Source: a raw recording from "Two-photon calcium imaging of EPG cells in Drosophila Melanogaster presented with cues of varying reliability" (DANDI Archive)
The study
The authors image EPG neurons, the head-direction (compass) cells of the Drosophila central complex, in head-fixed flies walking on an air-supported ball, with a bright stripe and/or wind as direction cues. They ask how cue reliability shapes the head-direction signal and how cues are combined and learned.

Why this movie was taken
It is one of many recordings, from a block with the stripe alone in closed loop (it moves with the fly's own turns), before stripe and wind were paired. Adult female, fly 30, 60D05/GCaMP7f; GCaMP7f brightens with calcium. The protocerebral bridge runs across the frame; each half maps the full circle of directions. Top: fluorescence, mean of 12 planes, so depth is lost. Bottom: rise above each pixel's 20th percentile in this clip, more smoothed; steady signal is removed and leftover brain movement can show. 183 frames, 0 to 59.48 s, about 0.33 s apart, 3 volumes averaged per frame; motion-corrected in plane, no bleaching correction, possibly rotated or mirrored, scale not recorded. Fly and stripe are not shown. Heading, sampled every 1.5 s, reads 0 degrees through 21 s, then varies between about -51 and 41 degrees, staying at 28 from 30 to 37.5 s.

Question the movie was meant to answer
Where along the bridge is EPG calcium raised over time, and does its position or strength vary with the fly's heading?

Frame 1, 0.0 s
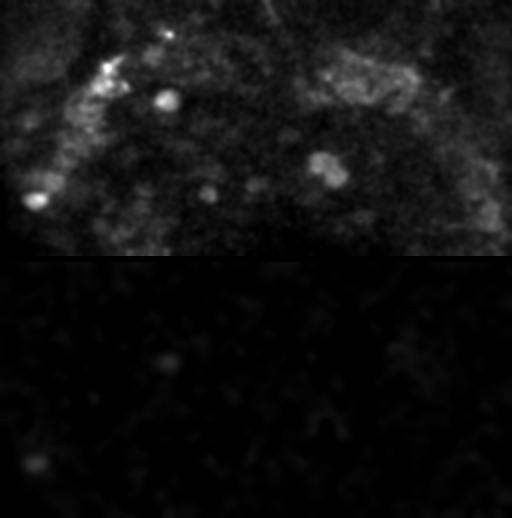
EPG neurons are the fly's compass cells. From other work, each has an arbor in one wedge of the ellipsoid body and sends axons to one glomerulus of the protocerebral bridge and to the gall. Excitatory loops and broad inhibition confine activity to one bump in the ellipsoid body, which appears as two matched bumps in the bridge, one per half. Turning signals shift the bump, while inhibitory ring neurons carrying stripe or wind information anchor it through plastic synapses. Here only the stripe guides it, so the test is whether bridge calcium follows heading and changes in strength.

The bridge shows as two limbs of an arch, with GCaMP7f brightest along the upper part and outer tip of one limb and more diffuse in the other. The compact round bodies beneath the arch are probably cell bodies, perhaps EPG somata. Heading reads 0 degrees, and no paired bump rises above baseline: only the outer-tip spot and one round body are faintly elevated. This does not mean the compass is silent, since a bump held in place for much of the clip would be subtracted. Raw brightness alone cannot locate it either, because expression and arbor density also differ along the bridge.

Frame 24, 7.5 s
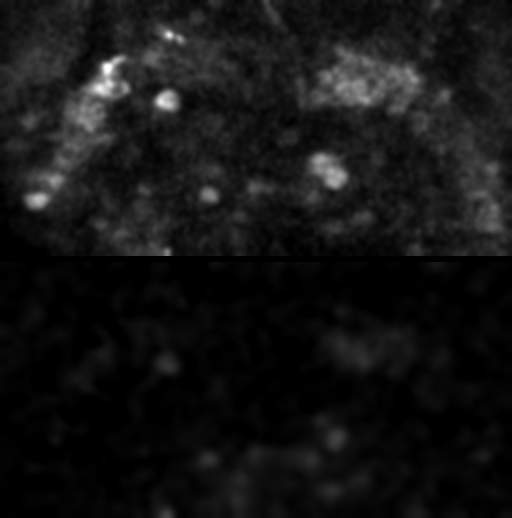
The compass stays quiet for most of this interval, as expected if the fly is not turning: heading reads 0 degrees throughout, and EPG calcium shows no lasting rise along the bridge until about 6 s. The outer-tip elevation seen at the start fades within a few seconds, so it was not a sustained bump.

By 7.5 s, GCaMP7f rises weakly across the inner, upper part of the more diffuse limb, with only a trace in the upper part of the other limb. That could be EPG activity strengthening without a change in direction; in other work, bump amplitude grows when flies move. However, several round bodies and tissue beneath the arch, outside the bridge, brighten at the same moment. Such a shared rise across unrelated structures fits a small shift of the brain in depth at least as well, since only in-plane motion was corrected. Without a clear matched pair or a heading change, this is not yet evidence of a moving bump.

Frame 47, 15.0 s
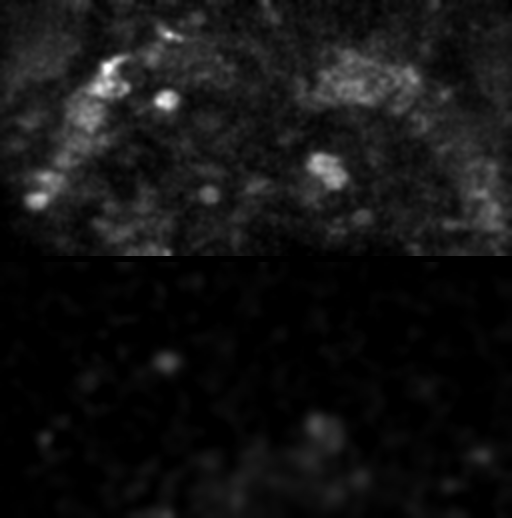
The compass shows no sign of shifting: heading still reads 0 degrees, and no matched pair of EPG bumps rises in the bridge. The weak rise in the inner, upper part of the diffuse limb is gone by 8.8 s, so it was at most a brief change in EPG activity, not a new heading held in the ring.

By 15.0 s there is a small elevation near the outer end of each limb. From other work, the two EPG bumps keep a fixed spacing along the bridge, so an outer position in one half pairs with an inner one in the other; two outer spots are not the expected pair.

The paired round bodies and diffuse tissue beneath the arch fade by about 10 s and brighten again from 12 to 14 s, this time without the upper bridge. The body standing out also changes from the lower to the upper of the pair. Slight brain movement in depth probably explains this, though somatic calcium remains possible.

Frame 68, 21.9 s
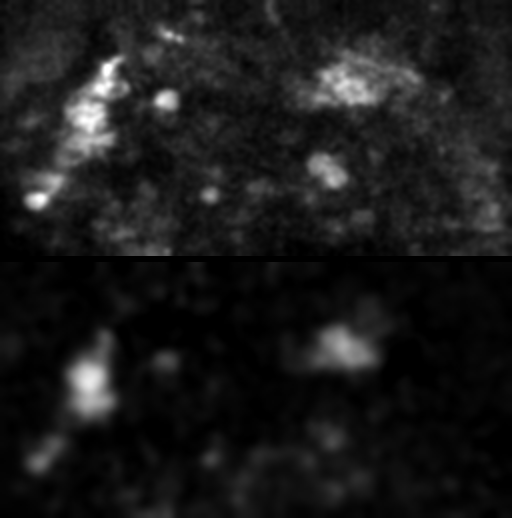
The EPG network now shows a strong pair of calcium rises, the first convincing bump in this clip. The bridge stays near baseline through 20.9 s, apart from a faint rise midway along the brighter limb from about 18 s. GCaMP7f then climbs there and in the inner, upper part of the diffuse limb, and by 21.9 s raw fluorescence at the peaks has roughly doubled. One rise per half, farther out in one than the other, fits the expected pairing. A smaller rise at the outer tip has no clear partner.

The round bodies and tissue beneath the arch brighten too, from 20.9 to 21.2 s, just before the bump becomes strong. The brain therefore probably shifted a little as the bump came on, perhaps because the fly moved. Such a shift cannot make the bump: the same structures brightened at 7.5 and 12.7 s while these bridge sites barely changed.

No comparably strong bump visibly travels here from elsewhere, so activity strengthened in place. Heading reads 0 degrees at 21.0 s, so movement-related input may be amplifying a weak bump before any large turn. A rapid shift between heading readings remains possible, and tracking cannot yet be judged.

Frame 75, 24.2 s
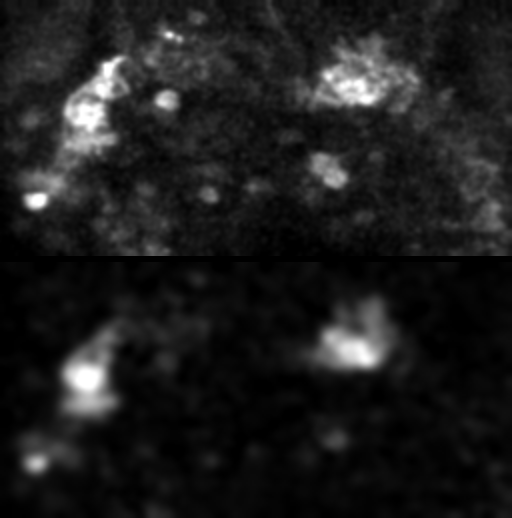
The EPG bump is now sustained: GCaMP7f stays high in the same part of each bridge half for over two seconds, rather than flashing on and off. Persistence of this kind is what recurrent excitation, probably reinforced by movement-related input, would produce; calcium and sensor decay alone are less likely to hold both rises this steadily.

The bump barely travels until the end. At 23.5 to 23.9 s the diffuse limb's rise trails inward, while the outer part of the brighter limb's rise and its outer tip strengthen. By 24.2 s this reverses: the diffuse limb's peak moves outward, and the brighter limb's rise loses its outer part and extends inward. The two halves thus shift the same way along the bridge, as expected for a small rotation of the bump.

The fly was turning: heading goes from -7 degrees at 22.5 s to 33 at 24.0 s. In other recordings of this study, including one from this fly, rising heading moves the bump the way it moves first here. The response is small for a 40 degree turn, though, and the reversal falls within one frame while the fine texture of the arbors changes, so brain movement may contribute.

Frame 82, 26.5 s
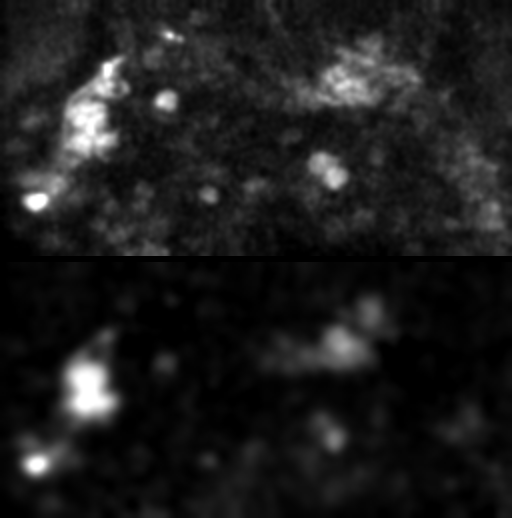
The EPG bump now seems to rotate slowly back the way it came. At 24.5 s it is strong and compact in both bridge halves, with the brighter limb's rise reaching inward. Over the next two seconds that rise spreads outward and the outer tip regains calcium, while the diffuse limb's peak fades and a weak trail grows toward the midline. Both halves thus shift the same way along the bridge, by roughly 40 degrees of the map, and gradually, which supports a real bump rotation better than the single-frame jump at 24.2 s. Turning signals relayed through the bridge could drive this, but the match is poor: heading falls from 33 degrees at 24.0 s to -33 at 25.5 s, and in other recordings of this study a fall moves the bump the opposite way.

The halves no longer match in strength: the diffuse limb dims in raw GCaMP7f too, while the brighter limb stays high. The bump may be reaching glomeruli with weaker expression there. The paired round bodies step up at 24.8 s and then stay fairly steady, so a depth shift explains the gradual dimming poorly. The dimming is therefore not clear evidence of a weaker compass signal.

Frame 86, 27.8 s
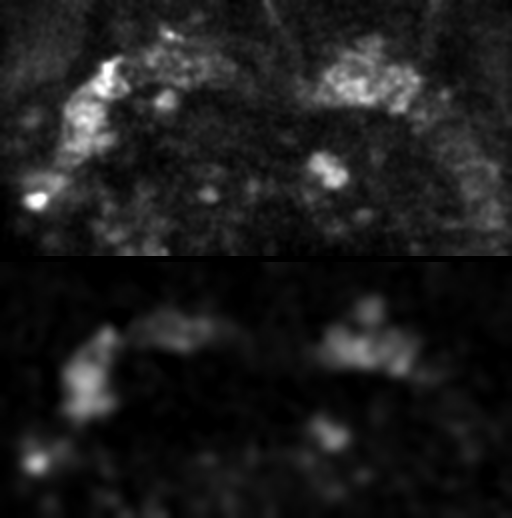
The EPG bump holds its place for about a second, then shifts abruptly. Through 27.5 s both peaks stay put; only the outer tip dims gradually, so the slow return rotation seems to have stalled. At 27.8 s GCaMP7f falls in the middle of the brighter limb and rises farther in, along the arch toward the midline. At the same moment the diffuse limb's rise extends outward and loses its midline trail. Both halves thus move the same way along the bridge, as at 24.2 s, which makes that earlier jump more likely to be a real rotation.

The old and new positions glow together, probably because calcium and sensor decay, plus volume averaging, smear a fast shift; a broader bump is also possible. The paired round bodies brighten modestly, but a depth shift alone poorly explains these coordinated, opposite changes within each limb.

The fly was turning around this time, with heading going from -33 degrees at 25.5 s to 30 at 27.0 s. But the bump had not moved by 27.5 s, and in other recordings of this study rising heading moves it the opposite way. The jump therefore looks less like tracking of this turn than like a reset of the compass against heading, unless a quicker turn fell between readings.

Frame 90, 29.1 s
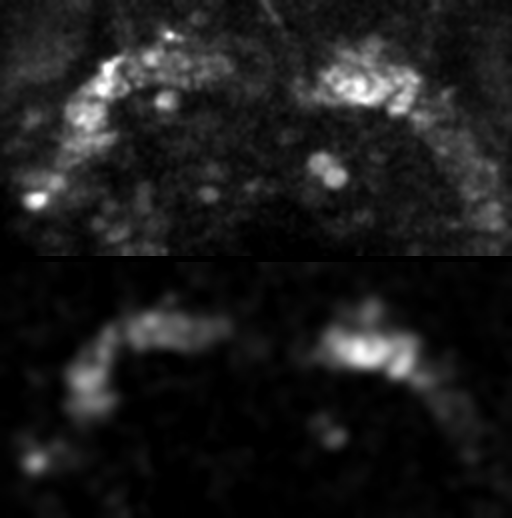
The EPG bump completes its shift and strengthens in the new position. By 28.1 s activity has moved on farther: GCaMP7f keeps climbing along the inner arch of one limb and in the outer part of the other, while the old middle site loses about half its rise. Taking each limb as a full circle, the bump has moved more than 100 degrees since 27.5 s, by far its largest displacement so far. In the diffuse limb the inner, upper peak brightens only modestly to 29.1 s, whereas its outer part and a faint extension beyond it gain much more. Because the round bodies fade by 29.1 s while the bridge brightens, a depth shift explains this gain poorly; stronger recurrent or movement-related excitation is more likely.

The old site in the middle of the brighter limb partly recovers by 28.8 s. Some of that is brain movement, because the outer tip and the round body beneath the inner arch dip sharply at 28.4 s and recover at the same time. EPG activity may still be broad, or the bump may be wavering between neighbouring directions.

Heading reads 41 degrees at 28.5 s, only 11 more than at 27.0 s, so the recorded turn is far smaller than the bump's displacement.

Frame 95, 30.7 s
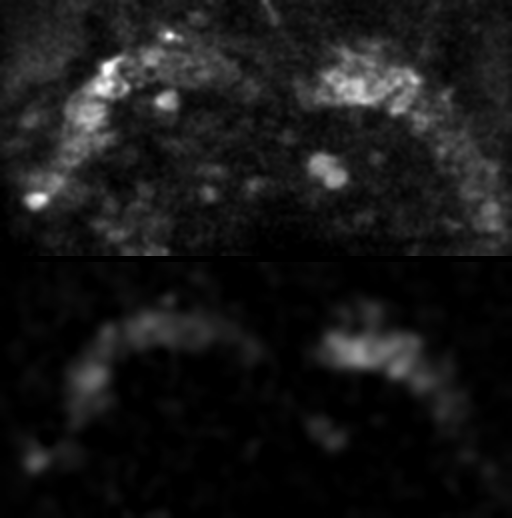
The EPG bump now loses strength without clearly changing position. GCaMP7f falls in both bridge halves from about 29.4 to 30.7 s, in the raw signal too, with a brief partial recovery near 30.1 s in the diffuse limb. The round bodies do not dim with the bridge, so bleaching or a depth shift explains this poorly. The decline is gradual, suggesting that EPG firing is waning rather than stopping at once.

Heading falls from 41 degrees at 28.5 s to 28 at 30.0 s and then stays there, so the fly has probably stopped turning and perhaps walking. In other work, bump amplitude is higher at higher rotational speed [PMC9729112]. Losing such drive would lower the bump's gain while recurrent excitation holds its place, though walking speed is not shown.

The middle and inner-arch sites of the brighter limb fade together, which favours broad activity over one site replacing the other. The far outer part of the diffuse limb brightens until about 29.7 s and then fades with the rest, so the 27.8 s shift goes a little farther before stalling.

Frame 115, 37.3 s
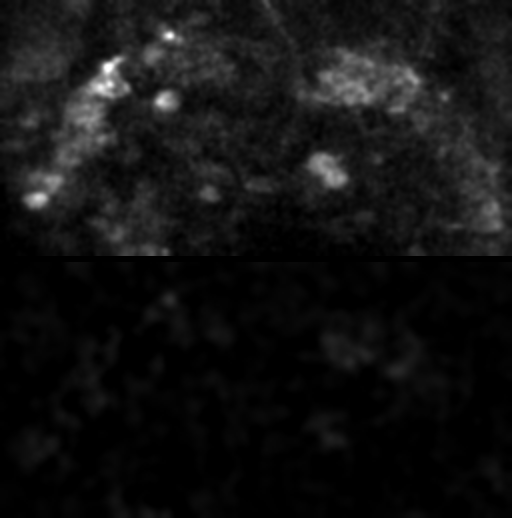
The EPG bump fades where it had shifted, reappears near its original position, then collapses, all while the fly's heading stays at 28 degrees. By 31.4 s GCaMP7f has dropped along the inner arch of the brighter limb, and by 33.3 s the whole pair is weak. From 34.3 s the middle site of that limb and the inner, upper part of the diffuse limb brighten again, while the outer parts stay low. The activity thus sits roughly 50 to 90 degrees back along the bridge map, a change of direction signal without a recorded turn.

The round bodies and tissue beneath the arch flare at 33.7 s, just before this return, and drop again at 36.3 s. The bridge falls with them, reaching near baseline by 37.3 s, and the weak remainder at 36.6 s lies again toward the shifted sites. Brain movement therefore brackets the episode. It is unlikely to create it, because similar flares before 16 s barely changed these bridge sites, but it makes the positions less certain.

Perhaps the fly moved without turning, displacing its brain slightly while movement-related drive revived the EPG network. When that drive ended, gain fell. A weak bump could remain hidden in the baseline.

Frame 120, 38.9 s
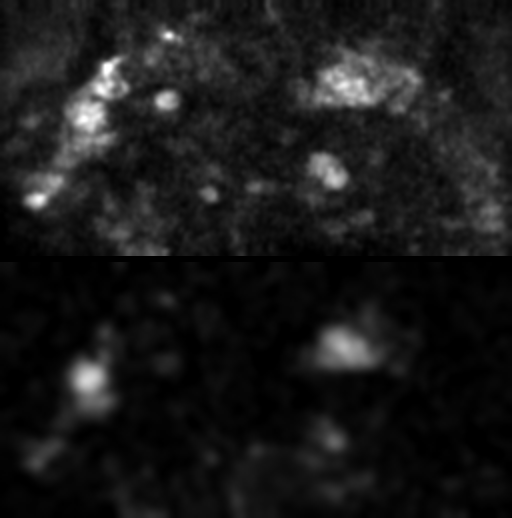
The EPG bump switches back on at the sites it occupied just before collapsing. Calcium stays near baseline through 38.2 s, with only a faint flicker at 37.9 s. GCaMP7f then rises together in the middle of the brighter limb and the inner, upper part of the diffuse limb, weakly at 38.6 s and strongly, in the raw signal too, by 38.9 s. Neither peak travels in from elsewhere, so gain has risen around roughly the same direction. A weak bump hidden in the baseline could have held it, or the stripe could have re-anchored it; this clip cannot separate them.

As at 21.9 s, the rise follows a long still period. Heading is still 28 degrees at 37.5 s and only 32 at 39.0 s, so the network strengthens with almost no net turn recorded. The outer tip, round bodies and tissue beneath the arch brighten over the same two frames, as they did when the first bump appeared, so the brain probably shifted as the fly began to move. Renewed movement-related drive, amplified by recurrent excitation, is therefore probable, though walking is not shown. The matched bridge pair rises far more than a depth shift alone would produce.

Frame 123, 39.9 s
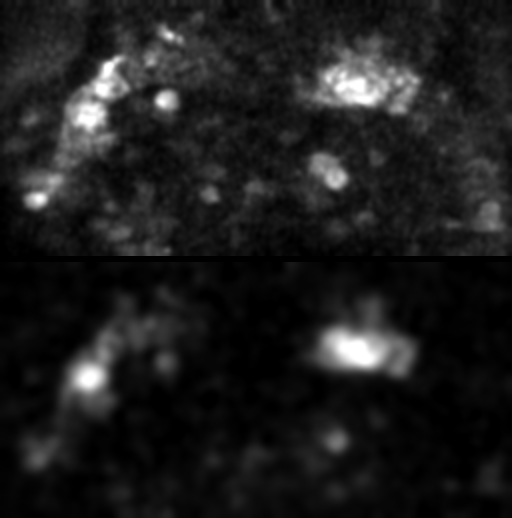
The EPG bump grows stronger and spreads in one direction along the bridge, which suggests the start of a rotation. From 39.2 s GCaMP7f climbs in the diffuse limb, its peak shifts slightly outward, and a separate patch farther out lights up by 39.5 s, probably a neighbouring glomerulus. Over the same frames the brighter limb gains a faint extension inward along the arch, while the edge just outside its middle site dims a little. Both halves thus shift the same way as at 27.8 s, but here gradually.

The original sites stay bright, so the bump has broadened more than moved. From other work, P-EN neurons carry turning signals from the bridge and excite EPG cells neighbouring the bump [PMC5440168]; such input would raise the leading edge before slow sensor decay clears the trailing one. Higher gain alone should widen both sides. The round bodies brighten much less than the new patches, so a depth shift explains this poorly.

A turn may well be behind it: heading falls from 32 degrees at 39.0 s to 13 by the next reading, and in other recordings of this study a fall moves the bump this way.

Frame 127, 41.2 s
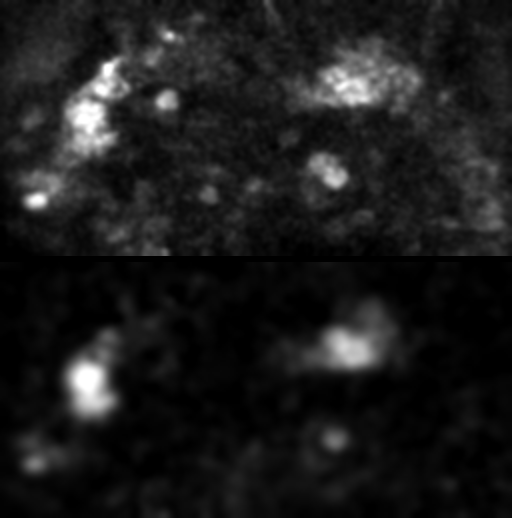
The EPG bump reverses direction rather than continuing the rotation that seemed to begin by 39.9 s, so that spread was at most a brief excursion. From 40.2 s GCaMP7f climbs just outside the middle site of the brighter limb and keeps climbing to 41.2 s, while the weak inward extension along the arch fades unevenly, returning briefly at 40.9 s. In the diffuse limb the outer patch is lost mostly by 40.9 s, the peak edges inward, and a faint trail toward the midline appears at 41.2 s. Both halves thus shift back the same way along the bridge over about a second. Heading does not explain the reversal: it reads 32 degrees at 39.0 s and 13 at 40.5 s, with no recorded turn back. The bump may be relaxing after an overshoot, or a brief turn may fall between readings.

The diffuse limb also dims while the brighter limb strengthens, as around 26.5 s. That repeat supports uneven expression or arbor density along the bridge over a true loss of gain. The paired round bodies stay nearly steady, so a depth shift explains this poorly.

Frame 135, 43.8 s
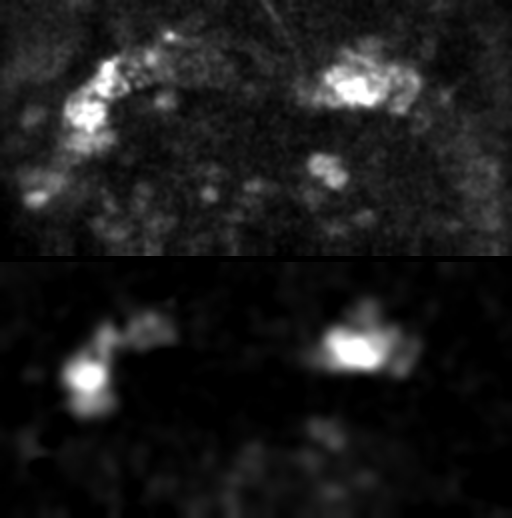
The EPG bump holds for about 1.5 s, then shifts back the way it moved at 27.8 and 39.9 s. Through 42.8 s both peaks stay put, with modest dimming in the diffuse limb around 42.2 s, so the reverse rotation has stalled. By 43.5 s GCaMP7f jumps in the diffuse limb, where an outer patch lights up, while a patch strengthens on the near part of the other limb's inner arch, just inward of the middle site. That limb's middle site loses its outer part, and both changes persist at 43.8 s. Both halves shifting together is what a rotation predicts, and a turn fits: heading falls from 16 degrees at 42.0 s to -6 at 43.5 s, which in other recordings of this study moves the bump this way. The original peaks remain bright, so the bump has also broadened and strengthened, and it stops well short of the 27.8 s position.

Brain movement clearly contributes here: the outer tip and the round body beneath the inner arch dim abruptly, and the paired bodies change which one stands out. The size of the shift is therefore uncertain.

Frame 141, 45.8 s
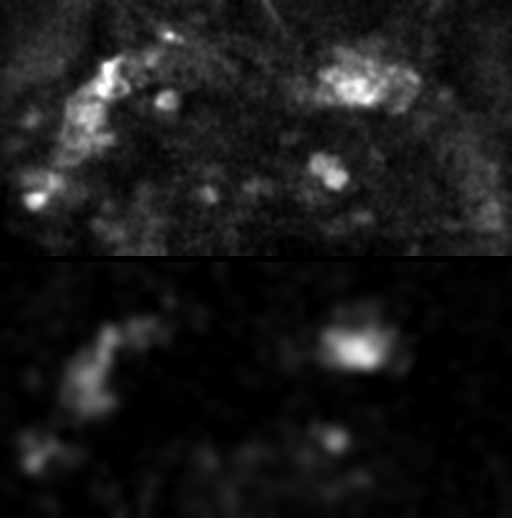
The EPG bump loses strength while roughly holding its place, although the fly turns. Heading goes from -6 degrees at 43.5 s to -51 at 45.0 s, yet beyond a brief strengthening of the inner-arch patch at 44.1 s the bump does not advance. A faithful compass should move by about one glomerulus for such a turn, so here it lags, holds back or is poorly updated.

GCaMP7f in the middle of the brighter limb falls quickly until 44.4 s, then plateaus and dims again by 45.8 s, while the diffuse limb fades more gradually but keeps its inner, upper peak. Raw fluorescence drops too. The first drop falls within the recorded turn, so loss of turning drive does not explain it; the later fading comes after heading settles near -51 and may reflect lower movement-related drive, though walking is not shown.

The outer tip and the round body beneath the inner arch recover by about 44.4 s, so returning brain position may account for part of the first drop; the later decline, with those structures fairly steady, is better evidence of falling gain. The inner-arch patch outlasts that recovery, so the 43.5 s shift was not only brain movement. It then weakens along with the diffuse limb's outer patch, its expected partner, so the bump is also narrowing.

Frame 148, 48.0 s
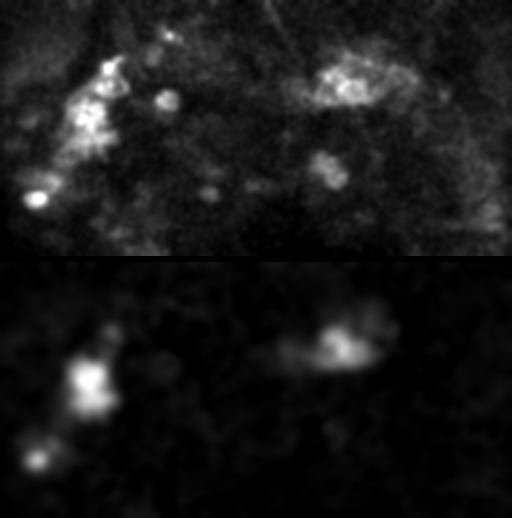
The EPG bump first narrows, then rotates back and strengthens, without the collapse that its fading at 45.8 s might have foreshadowed. From 46.1 s the brighter limb's inner-arch patch fades unevenly while its middle site becomes more distinct. From about 47.4 s the diffuse limb's peak edges inward, growing a midline trail by 48.0 s. In that last frame GCaMP7f rises sharply in the brighter limb's middle site and outer tip, in the raw signal too. Both halves thus shift as around 26.5 and 41.2 s.

Here the shift and the gain fit the fly's turning. Heading stays near -50 degrees until 46.5 s, while the bump is weak, then rises to -7 by 48.0 s. In other recordings of this study rising heading moves the bump this way, and turning would also strengthen it.

The round bodies, which fade early, stay dim at the final rise, so a depth shift explains it poorly. The outer tip again gains alongside the midline trail, its expected partner, so the tip probably carries some EPG signal. The unequal strengths again suggest uneven labelling, though added gain is likely.

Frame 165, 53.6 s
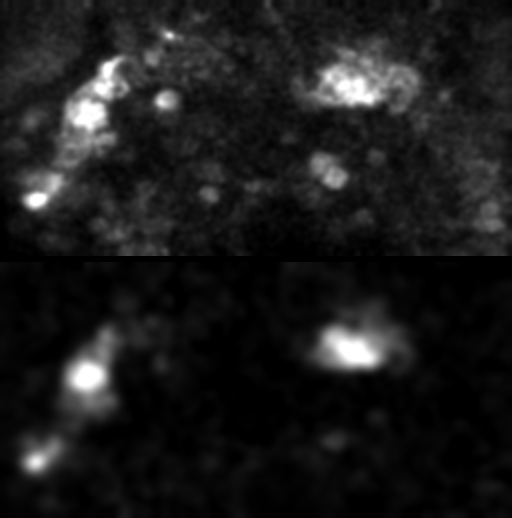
The EPG bump swings back by about a second after the 48.0 s rotation, loses strength in place, then surges. By 49.0 s calcium rises in the diffuse limb, whose peak moves outward. The outer tip and the round body beneath the inner arch dip sharply at 48.7 s and recover within a second, while other round bodies brighten, so brain movement contributes to this swing. From 50.0 to 52.6 s both peaks stay put and fade, more so in the diffuse limb. Heading stays at 7 to 8 degrees from 49.5 to 52.5 s, so the compass holds a constant direction while its gain slowly falls, yet it remains far from baseline.

At 52.9 s both halves brighten in place, with the midline trail and outer tip rising too. By 53.6 s GCaMP7f has climbed strongly in the diffuse limb, in the raw signal too, and its outer edge fills in, while the brighter limb's rise loses its outer part and favours its inner side. That is a matched, small shift as at 27.8 s. Turning input fits both the surge and the shift: heading is falling at this time, from 8 degrees at 52.5 s toward -29 at the next reading, the sign that moves the bump this way in other recordings of this study. The round bodies change only modestly.

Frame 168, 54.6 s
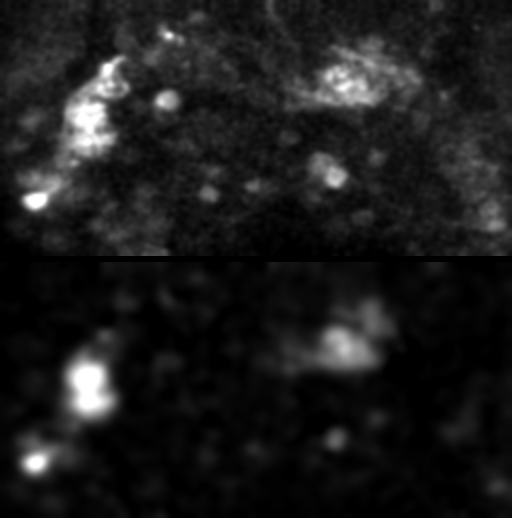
The EPG bump rotates back within a second, undoing the small shift at 53.6 s. GCaMP7f spreads outward in the brighter limb, first weakly at 53.9 s and strongly by 54.6 s, while its inward extension fades. The diffuse limb holds until 53.9 s, then dims in the raw signal too, loses its outer edge and strengthens its midline trail by 54.6 s. Both halves thus shift the same way along the bridge, as around 26.5, 41.2 and 48.0 s. Turning may drive it: heading had fallen to -29 degrees by 54.0 s and then begins to rise, the sign that moves the bump this way in other recordings of this study.

One half brightens as the other dims, so this is not a simple fall in gain; uneven labelling again fits. A patch at the upper, outer edge of the diffuse limb persists against the rotation, and one of the paired round bodies brightens as the arbor texture changes, so a slight depth shift probably contributes. The outer tip was already bright before the midline trail strengthened, so their link stays uncertain.

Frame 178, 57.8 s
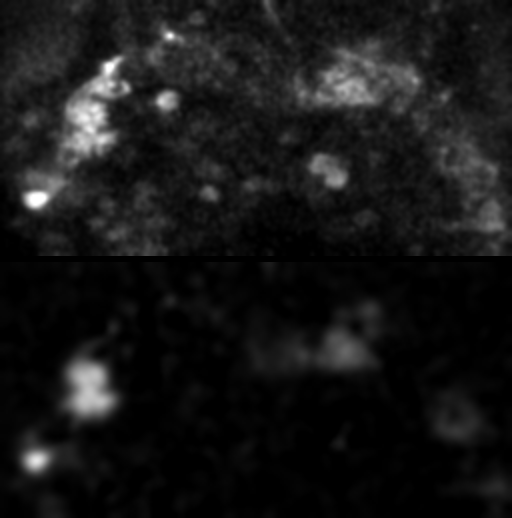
The EPG bump wanes nearly in place, losing gain more than changing direction. After a brief disturbance at 55.6 s, GCaMP7f falls steadily from 56.2 to 57.8 s in both bridge halves, in the raw signal too. Heading rises from -11 degrees at 55.5 s to 13 at 57.0 s, so the fade begins while the fly is still turning. Recurrent excitation probably holds the weakening bump, but what lowers its gain is not shown.

At 55.6 s the diffuse limb brightens while the brighter limb loses its outer part, like a small rotation. But the outer tip and the round body beneath the inner arch dim sharply then, and all largely reverse by 56.2 s, so brain movement probably dominates, as at 43.5 s.

Through the fade, the diffuse limb keeps a midline trail, and a faint ring far out along it, already detectable at 54.6 s, becomes clearer. These sites are neighbouring directions across the map's wrap-around, so they fit a bump sitting slightly farther back, the direction expected for the recorded turn. The same ring appeared around 26.5 to 27.5 s, when the bump was also in this position. The paired bodies were bright then and dim now, so a depth shift explains the ring poorly.

